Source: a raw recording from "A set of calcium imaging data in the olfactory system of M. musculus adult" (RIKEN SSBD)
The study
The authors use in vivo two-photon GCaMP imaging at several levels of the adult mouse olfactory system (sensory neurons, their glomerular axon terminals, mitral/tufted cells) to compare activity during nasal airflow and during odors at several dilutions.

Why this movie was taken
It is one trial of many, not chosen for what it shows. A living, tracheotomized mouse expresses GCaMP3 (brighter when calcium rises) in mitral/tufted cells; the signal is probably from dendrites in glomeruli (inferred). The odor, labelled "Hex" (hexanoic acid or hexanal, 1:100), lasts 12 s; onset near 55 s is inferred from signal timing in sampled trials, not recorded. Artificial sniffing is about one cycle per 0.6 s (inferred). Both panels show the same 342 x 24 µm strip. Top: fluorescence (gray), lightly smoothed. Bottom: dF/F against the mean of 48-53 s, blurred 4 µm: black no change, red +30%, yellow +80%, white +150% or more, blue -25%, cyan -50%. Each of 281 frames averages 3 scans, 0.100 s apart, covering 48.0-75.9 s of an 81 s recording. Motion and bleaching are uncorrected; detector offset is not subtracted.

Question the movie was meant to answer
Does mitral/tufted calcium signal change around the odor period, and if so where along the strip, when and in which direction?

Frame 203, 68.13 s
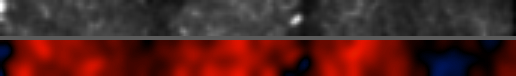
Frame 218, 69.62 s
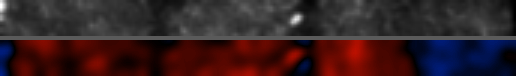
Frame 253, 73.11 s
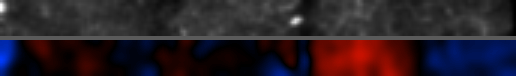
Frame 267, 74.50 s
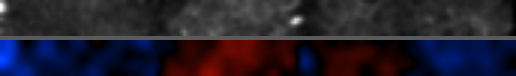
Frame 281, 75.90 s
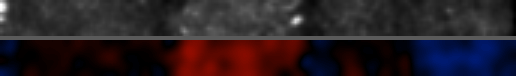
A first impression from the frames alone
Most strongly excited glomerulus falls below rest and loses its airflow beat after odor. The frames show the far-end zone sinking to about 8% below baseline after 68.3 s and staying there for over 7 s, within the same border as the response, while the middle zone continues to pulse. Notes record that its small pre-odor beat disappears and that sister trials share the after-state. Bleaching should dim the tufts but leave most of their beat. Inference: lasting presynaptic or periglomerular inhibition, afterhyperpolarization, or adapted receptor neurons that stop responding to airflow. The pre-odor beat was small, so its loss needs statistical support.

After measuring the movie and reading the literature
Strongest odor-driven glomerulus goes quiet after the odor
In 4 of 4 trials from one imaging field, the patch of smell-relay dendrites that the odor excited most fell below its resting calcium level after the odor and showed no detectable pulsing with the artificial sniffs for about 7 seconds, while other patches kept pulsing.

Limits first: all evidence is one glomerulus-like zone, one odor and four trials of one field, with no no-odor control, axon imaging or drug. The cause is untested.

Mitral and tufted cells send a dendritic tuft into one glomerulus, so each bright zone probably reports the output cells of one odor channel. Even without odor the zones pulse with the 0.6 s artificial sniff. Does the most excited zone fall quiet after the odor?

It does, in 4 of 4 trials. The far-end zone rose about 150-175% during odor, passed below rest 1-2 s after odor offset, and sank with a time constant of 1-2.5 s to a floor held to the movie's end, still slowly falling in one trial. The deficit is about 8-12% by the colour scale and 15-22% by the gray panel, which probably has a black level removed. The sign flips at the response border.

The pre-odor beat needed support. It was 2.1-3.0% of brightness, above other frequencies in 4 of 4 trials, and 0.3-0.7% afterward, near background. An injected equal beat was always recovered. Absolute amplitude fell 79-91%, in every sub-zone and in the colour panel too. Irregular fluctuation also dropped to near frame noise, without overlap.

Against a perfectly selective effect, zone C's fractional beat fell modestly in 4 of 4, though its absolute beat changed only -9 to +8%. The middle zone, the second-strongest responder, lost about a third to half of its beat for some seconds while still elevated, and had largely regained it in three of four trials. A graded effect is possible, but so are indicator saturation and lingering odor.

Could processing create this? Averaging three scans and blurring are constant over time and leave the 1.67 Hz beat visible before odor; no pixel there is clipped. The excerpt hides the last 5 s. The 48-53 s baseline is active, so the 'deficit' may be loss of resting activity rather than extra hyperpolarization. Bleaching should preserve fractional beat; the beat is back at each later trial's start, although resting brightness barely recovered between two of the trials. Lateral drift was under about half a micrometre.

Reduced sensory drive is my leading guess (PMC8059884; PMC4585128), but wild-type receptor neurons can recover quickly (PMC7198493), and intrinsic adaptation or inhibition fits equally well.

Post-odor suppression of odor-excited glomeruli is already published for mouse mitral/tufted dendrites (PMC13066794). What I did not find is loss of the airflow rhythm in that glomerulus; the probable source paper could not be opened. Imaging axon terminals of the same glomerulus is the decisive next test.

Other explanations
1. Bleaching, including extra bleaching of calcium-bound indicator in the bright zone (about 3% as sole cause). Against: fractional beat should survive, and an equal injected beat is recovered; other zones do not dip; R is flat after 72 s in 3 of 4. For: trial 17 keeps falling, and a small part of the deficit may be bleaching. R at trial end and next start (file order assumed consecutive): 140 to 167, 138 to 143, 119 to 189. The second step shows little recovery, but C brightness also fell between those trials (181 to 146), so brightness is a poor recovery test. The beat is back at each later start (3 of 3).
2. Focus or lateral drift (about 3%). For: the bright spot moved about 1-2 display px (0.2-0.5 µm) in every trial. Against: R's pattern correlation stays 0.90-0.96, all R blocks dim, M stays bright, timing is locked to odor offset. Axial drift was not measured directly.
3. Airflow weakened at odor offset (about 2%). For: C's fractional beat fell in 4/4. Against: C's absolute beat changed only -9 to +8%, R's by -79 to -91%.
4. Indicator nonlinearity at low calcium, or blood-volume/absorption change (about 4%). The first can shrink a beat but needs calcium below rest; the second would not remove fractional fluctuation.
5. Pre-odor beat is noise or neighbour spill (about 3%). It exceeds other frequencies in 4/4 and is present across R's sub-zones, -0.7 to -1.3 rad from C, so it is not simple spill from C; out-of-focus tissue is not excluded.
6. Lingering odor (about 1% for the quiet state) would excite; it may explain M's slow decay.

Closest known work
Nearest: PMC13066794 (opened, passages; iScience 2026). Mouse mitral/tufted dendrites in glomeruli, GCaMP6f, 5 s odors. Same: ON-responding glomeruli are suppressed after odor, others are active, for seconds or longer. Differs: population-pattern analysis; the passages read give no sniff-locked beat of a glomerulus or its loss, and no artificial sniffing. Left as new: loss of the airflow beat and of irregular fluctuation in that glomerulus.
PMC8059884 (opened in part): mitral/tufted suppression usually accompanied by glutamate below baseline; odor period to 0.5 s after offset.
PMC4585128 (opened in part): after 30 s of odor, glomerular odor responses are reduced for minutes, mainly peripherally; tests later odor responses, not resting level or airflow beat.
PMC7198493 (opened in part): odor or mechanical stimulation silences receptor neurons lacking OMP; wild-type neurons recover.
PMC5719977 (opened in part): mitral adaptation to background odor, Thy1-GCaMP3; passages read do not treat post-odor rest.
PMC13116878 (opened in part): basal glomerular activity is partly airflow-driven, so a floor below rest is plausible.
PMC5960692 (opened in part): fly post-odor patterns; only an analogy.
Patterson et al. 2013 (cited in PMC8059884): not opened.

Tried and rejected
Duplicate frames: none. Bleaching, drift and airflow failure rejected as sole causes. Display clipping: none in R. Correlation with C was a poor beat test because phases differ (r 0.15-0.30 even before odor); replaced by fits at the sniff frequency with other-frequency controls and injection. The bright spot is not an inert control: it carries the C rhythm. Resting brightness does not cleanly show recovery between trials.
Not possible: last 5 s, recovery time, axon terminals, drugs, no-odor trials. One search on receptor-neuron inhibition was refused at the limit.

